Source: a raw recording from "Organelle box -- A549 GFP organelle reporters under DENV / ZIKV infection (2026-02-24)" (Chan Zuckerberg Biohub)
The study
Live A549 human lung adenocarcinoma cells, each well carrying one GFP-tagged organelle marker (MAP4, TOMM70, VPS35, ATG101, RAB11A or PEX3), were imaged in 3D every 6 h on a spinning-disk confocal, in two uninfected replicate wells and in dengue- and Zika-infected wells. The collection pairs organelle reporters with label-free phase across these conditions.

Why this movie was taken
It is one of nine PEX3 fields from the Zika well D6; dengue (C6) and uninfected (A6, B6) fields share its layout, scale and fixed contrast. Left panel: GFP-PEX3, marking peroxisomes, as the archive's maximum projection, which may not span the cells' whole depth; gamma 0.7, reduced in size, brightest parts may saturate. Right panel: one plane of phase reconstructed from brightfield. 0.352 µm per pixel. Four frames, at 0, 6, 12 and 18 h after the first; filming began a few hours after virus was added, exact time and dose not given. No channel shows which cells are infected. Cells can move, divide or detach unseen between frames. Bleaching, drift and focus are uncorrected. Fields of one well may overlap and are not independent replicates. The field was not chosen for what it shows and may be uneventful.

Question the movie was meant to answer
In a Zika-exposed well, do the abundance, brightness or distribution of PEX3-marked peroxisomes, or cell shape and number, change over 18 h, or stay the same?

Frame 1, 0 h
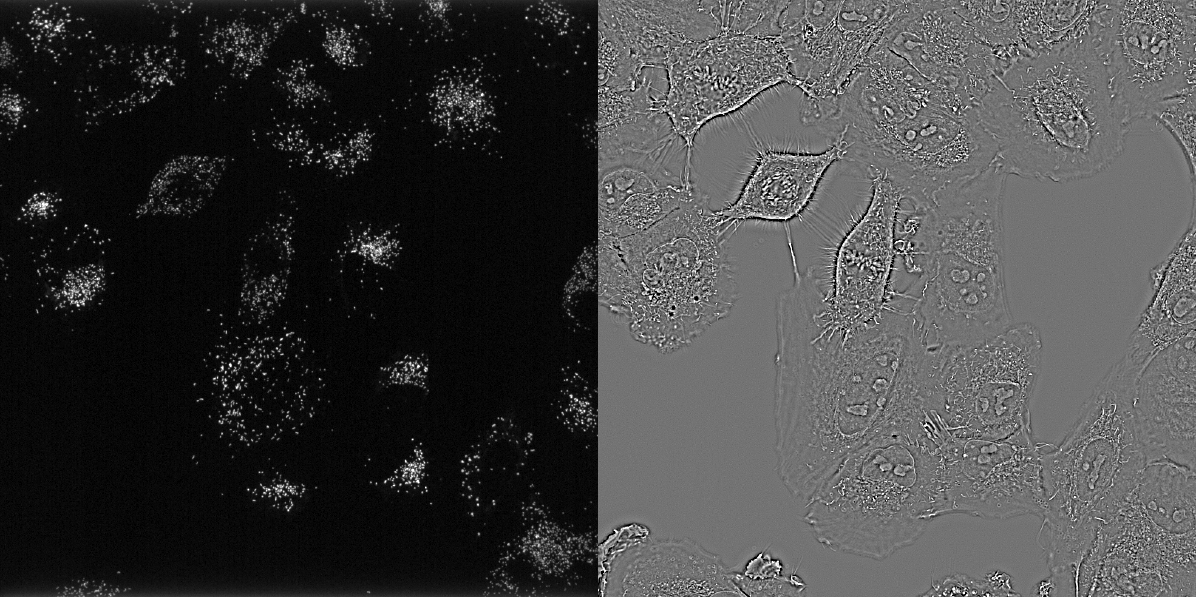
These A549 lung epithelial cells house their lipid and peroxide chemistry partly in peroxisomes, which shorten very-long-chain fatty acids, start ether-lipid synthesis and break down hydrogen peroxide. PEX3 sits in the peroxisomal membrane and docks PEX19, which delivers newly made membrane proteins, so each GFP-PEX3 punctum should be one peroxisome or a tight group. Peroxisomes also carry MAVS, an antiviral signalling adaptor. In other work Zika capsid protein binds PEX19 and lowers peroxisome abundance in A549 cells, but the loss largely survives disruption of that binding (PMC8874546). The film asks whether loss appears here.

At this first time point, already a few hours after virus addition, the cells keep abundant, discrete peroxisomes, tightly beside the nucleus in some and scattered around the nuclear region in one large, spread cell. The population is dividing: three neighbouring cells have pulled in their edges, hang on retraction fibres and contain rod-like condensed chromosomes, two in a plate and one in a ring, with no nucleoli. They are in prometaphase or metaphase. In the two most contracted, the peroxisomes leave the chromosome zone clear and fill the cytoplasm around or on both sides of it, which would let both daughters inherit some. Puncta in the three look roughly 35–50% dimmer than in flat neighbours, probably because these cells are thicker and partly outside the projection. The rest form a patchy sheet with about a quarter of the ground open. None of this identifies infection.

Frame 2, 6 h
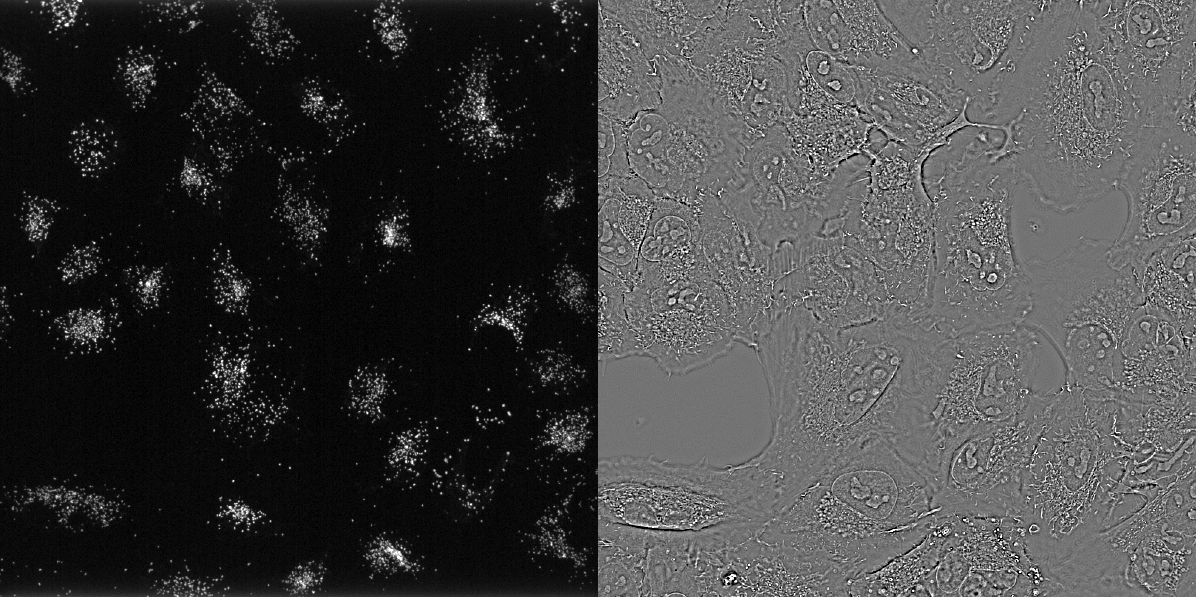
The cells have closed most of the open ground over these 6 h, cutting it from about 26% to 6% of the field by spreading, moving and probably adding cells through division or entry from outside. One wide gap has shrunk to small pockets, while a larger opening remains beside the large spread cell. The three mitotic cells of 0 h are no longer seen as such: no clear chromosome plate is visible where they stood, and more peroxisome clusters now fill the area. Mitosis in cultured epithelial cells normally lasts an hour or so, so they have probably divided and respread, although single cells cannot be traced with certainty across 6 h. One cell among them still has concave, contracted borders and a branched tether, which fits a cell still respreading or being stretched by its neighbours.

Peroxisomes stay abundant and discrete, with no field-wide loss. The tethered cell and a flatter granular neighbour carry dimmer, fine puncta; they could be daughters of the dividing cells, or simply express less reporter. In the large spread cell, the puncta now gather more densely on one side instead of ringing the nuclear region, and half the PEX3 signal lies within about 9 µm of its centre, against 13 µm before. Microtubule-based transport as the cell reshapes probably does this. None of this singles out infection.

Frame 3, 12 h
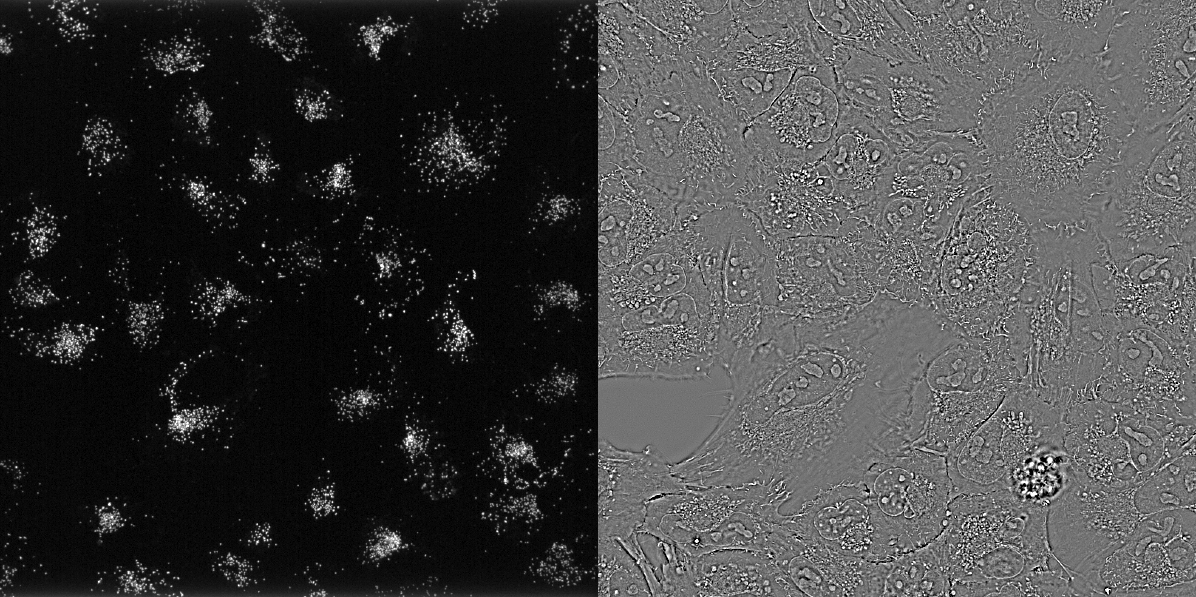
The cells are closing into a nearly continuous sheet, with only about 2% of the ground still open. The pockets on the far side have filled, and the opening beside the large spread cell has narrowed as that cell and its neighbours advance into it. The upper-central cells that had contracted edges and a branched tether at 6 h now lie flat.

Among flat neighbours, one compact, blebbed body about 18 µm across has appeared, probably a dying or dead cell. Dim, blurred PEX3 puncta outline lobes there, so it may still hold peroxisomes. One such death also fits ordinary culture turnover, so it does not indicate Zika.

Peroxisomes remain abundant, with no field-wide loss, but some cells have redistributed them. The large spread cell now has a dense cluster at one side of its nucleus and a thin trail along the nuclear margin, with half its PEX3 signal within about 5 µm of the centre. A vesicle-rich neighbour keeps a juxtanuclear cluster plus puncta near its periphery. Microtubule transport during reshaping probably explains this. In other work, Zika replication vesicles gather at the microtubule-organizing centre on one side of the nucleus in A549 cells (PMC13288479), so an infected cell could crowd organelles there too, but nothing here tests that. One sparsely marked central cell could reflect low reporter expression or fewer peroxisomes.

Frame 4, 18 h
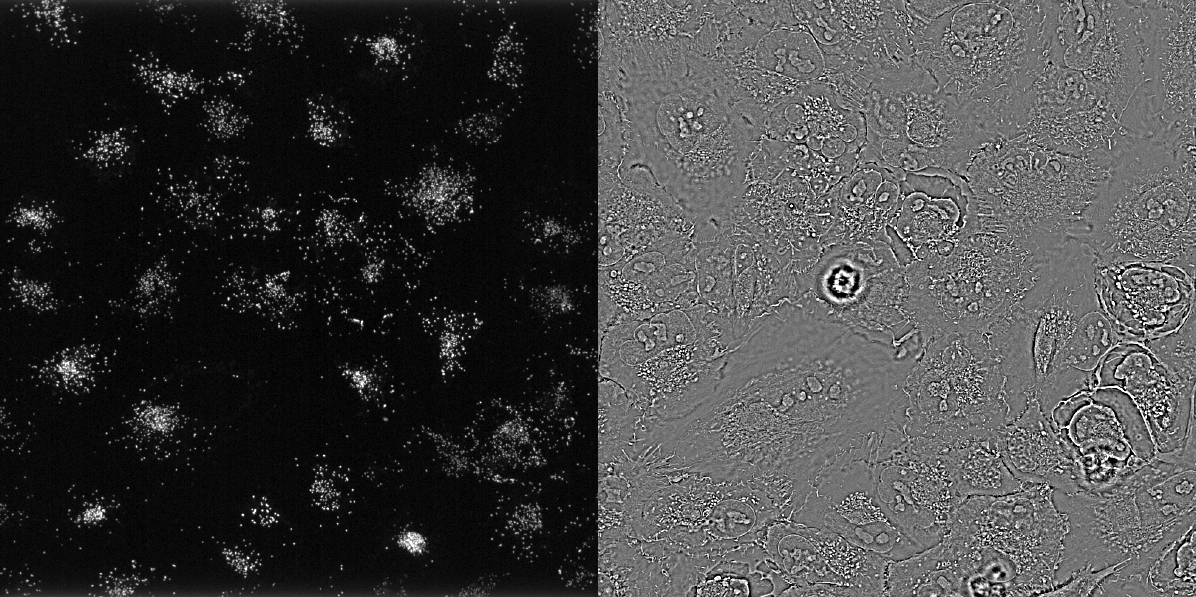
The cells have filled the last large gap, completing the sheet, but several are now retracting within it. A cluster of three on one side, one upper-central cell and others at the field edge have thick borders around a shrunken body, and in several smooth crescent compartments up to about 10 µm wide lie between that body and its outer boundary. These could be large vacuoles, space opened as the cell pulls away from its neighbours, or one cell sitting inside another. The best-resolved of these cells still show nuclei with nucleoli and no condensed chromosomes, which argues against division. Compact refractile bodies lie in the sheet, probably dying cells or debris.

Zika drives cytoplasmic vacuolization and death without caspases in other cells, such as myoblasts (PMC7508361). Similar crescent-bearing cells appear at this time in two other fields of the Zika well but were not obvious in fields from the two uninfected wells, which makes infection a plausible cause. It is not shown, because infection is unmarked and this is one well.

Peroxisomes remain abundant, so no field-wide loss has appeared by 18 h. In the large spread cell the trail along the nuclear margin has nearly gone, leaving one dense juxtanuclear cluster no tighter than at 12 h. Several other central cells spread their puncta more loosely, so redistribution follows no common direction. Some retracted cells show dimmer, softer puncta, although the upper-central one does not; thickness or depth outside the projection may contribute, as may real loss.

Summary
These A549 cells keep membrane-bound peroxisomes, where PEX3 helps insert new membrane proteins, and reposition them as the epithelium divides and spreads. At 0 h the cells formed a patchy sheet with about a quarter of the ground open. Three neighbouring cells were in mitosis, with condensed chromosomes and retraction fibres, and dim puncta that in the two most contracted were kept clear of the chromosomes; other cells had tight juxtanuclear groups or looser scatters. By 6 h the open ground had fallen to about 6%, no clear chromosome plate remained there, and one contracted cell kept a branched tether that was gone by 12 h. The sheet was nearly continuous at 12 h, when one blebbed, probably dying body appeared, and complete at 18 h. By then several cells had retracted inside thick borders, some around smooth crescent compartments, and more refractile bodies were present. Peroxisomes stayed abundant throughout. What appears to be the same large central cell went from puncta around its nuclear region (0 h) to a one-sided gathering (6 h), a cluster plus perinuclear trail (12 h) and one dense cluster (18 h), while other cells stayed loosely scattered.

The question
Partly. PEX3-marked peroxisomes showed no field-wide loss: detectable puncta rose from about 1,400 to 1,900 as cells filled the field, their number per covered area stayed level within about 10%, and their median brightness hardly changed. Two other fields of the Zika well also showed no sustained loss; uninfected fields kept or slightly raised their density. Counts per cell were not measured, clusters merge, and the projection may miss depth. Distribution changed in individual cells but in no common direction. Cell occupancy rose, most from 0 to 6 h, and uninfected fields closed their gaps too, so that is ordinary growth and spreading. The change in shape that may matter is the 18 h retraction with crescent compartments, seen in all three Zika fields examined and not obvious in uninfected fields from two wells. Infection is a plausible cause, but cells are unmarked and one Zika well cannot separate virus from well. Loss confined to a few infected cells could be missed.

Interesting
1. The large central cell gathers its peroxisomes to one side of its nucleus: half its PEX3 signal lies within about 13 µm of the centre at 0 h and 5 µm by 12 h, then stays so. This could reflect dynein-driven transport toward the centrosome as the cell reshapes. Zika also gathers its replication vesicles at the microtubule-organizing centre in A549 cells (PMC13288479), but uninfected cells cluster peroxisomes beside the nucleus as well. The redistribution is fairly clear, the mechanism a guess. Minute-scale imaging with centrosome and viral markers, with and without dynein inhibition, would test it.

2. Several retracted cells with smooth crescent compartments lie close together at 18 h. Zika-type vacuolization, known from other cells (PMC7508361), local spread of infection, cell-in-cell engulfment or shared stress could explain them. The structures are clear, their nature and cause uncertain. Viral envelope staining, an ER or membrane marker, a caspase reporter and more matched uninfected fields would separate these.

3. The three mitotic cells at 0 h show dim, fine peroxisomes, and in the two most contracted these are spread away from the chromosomes, which could help both daughters inherit them. The arrangement is clear; the dimness may be thickness or real. It warns that a dim, contracted cell in a single frame need not be infected. Full-depth imaging of PEX3 through division, with a DNA marker, would test this.

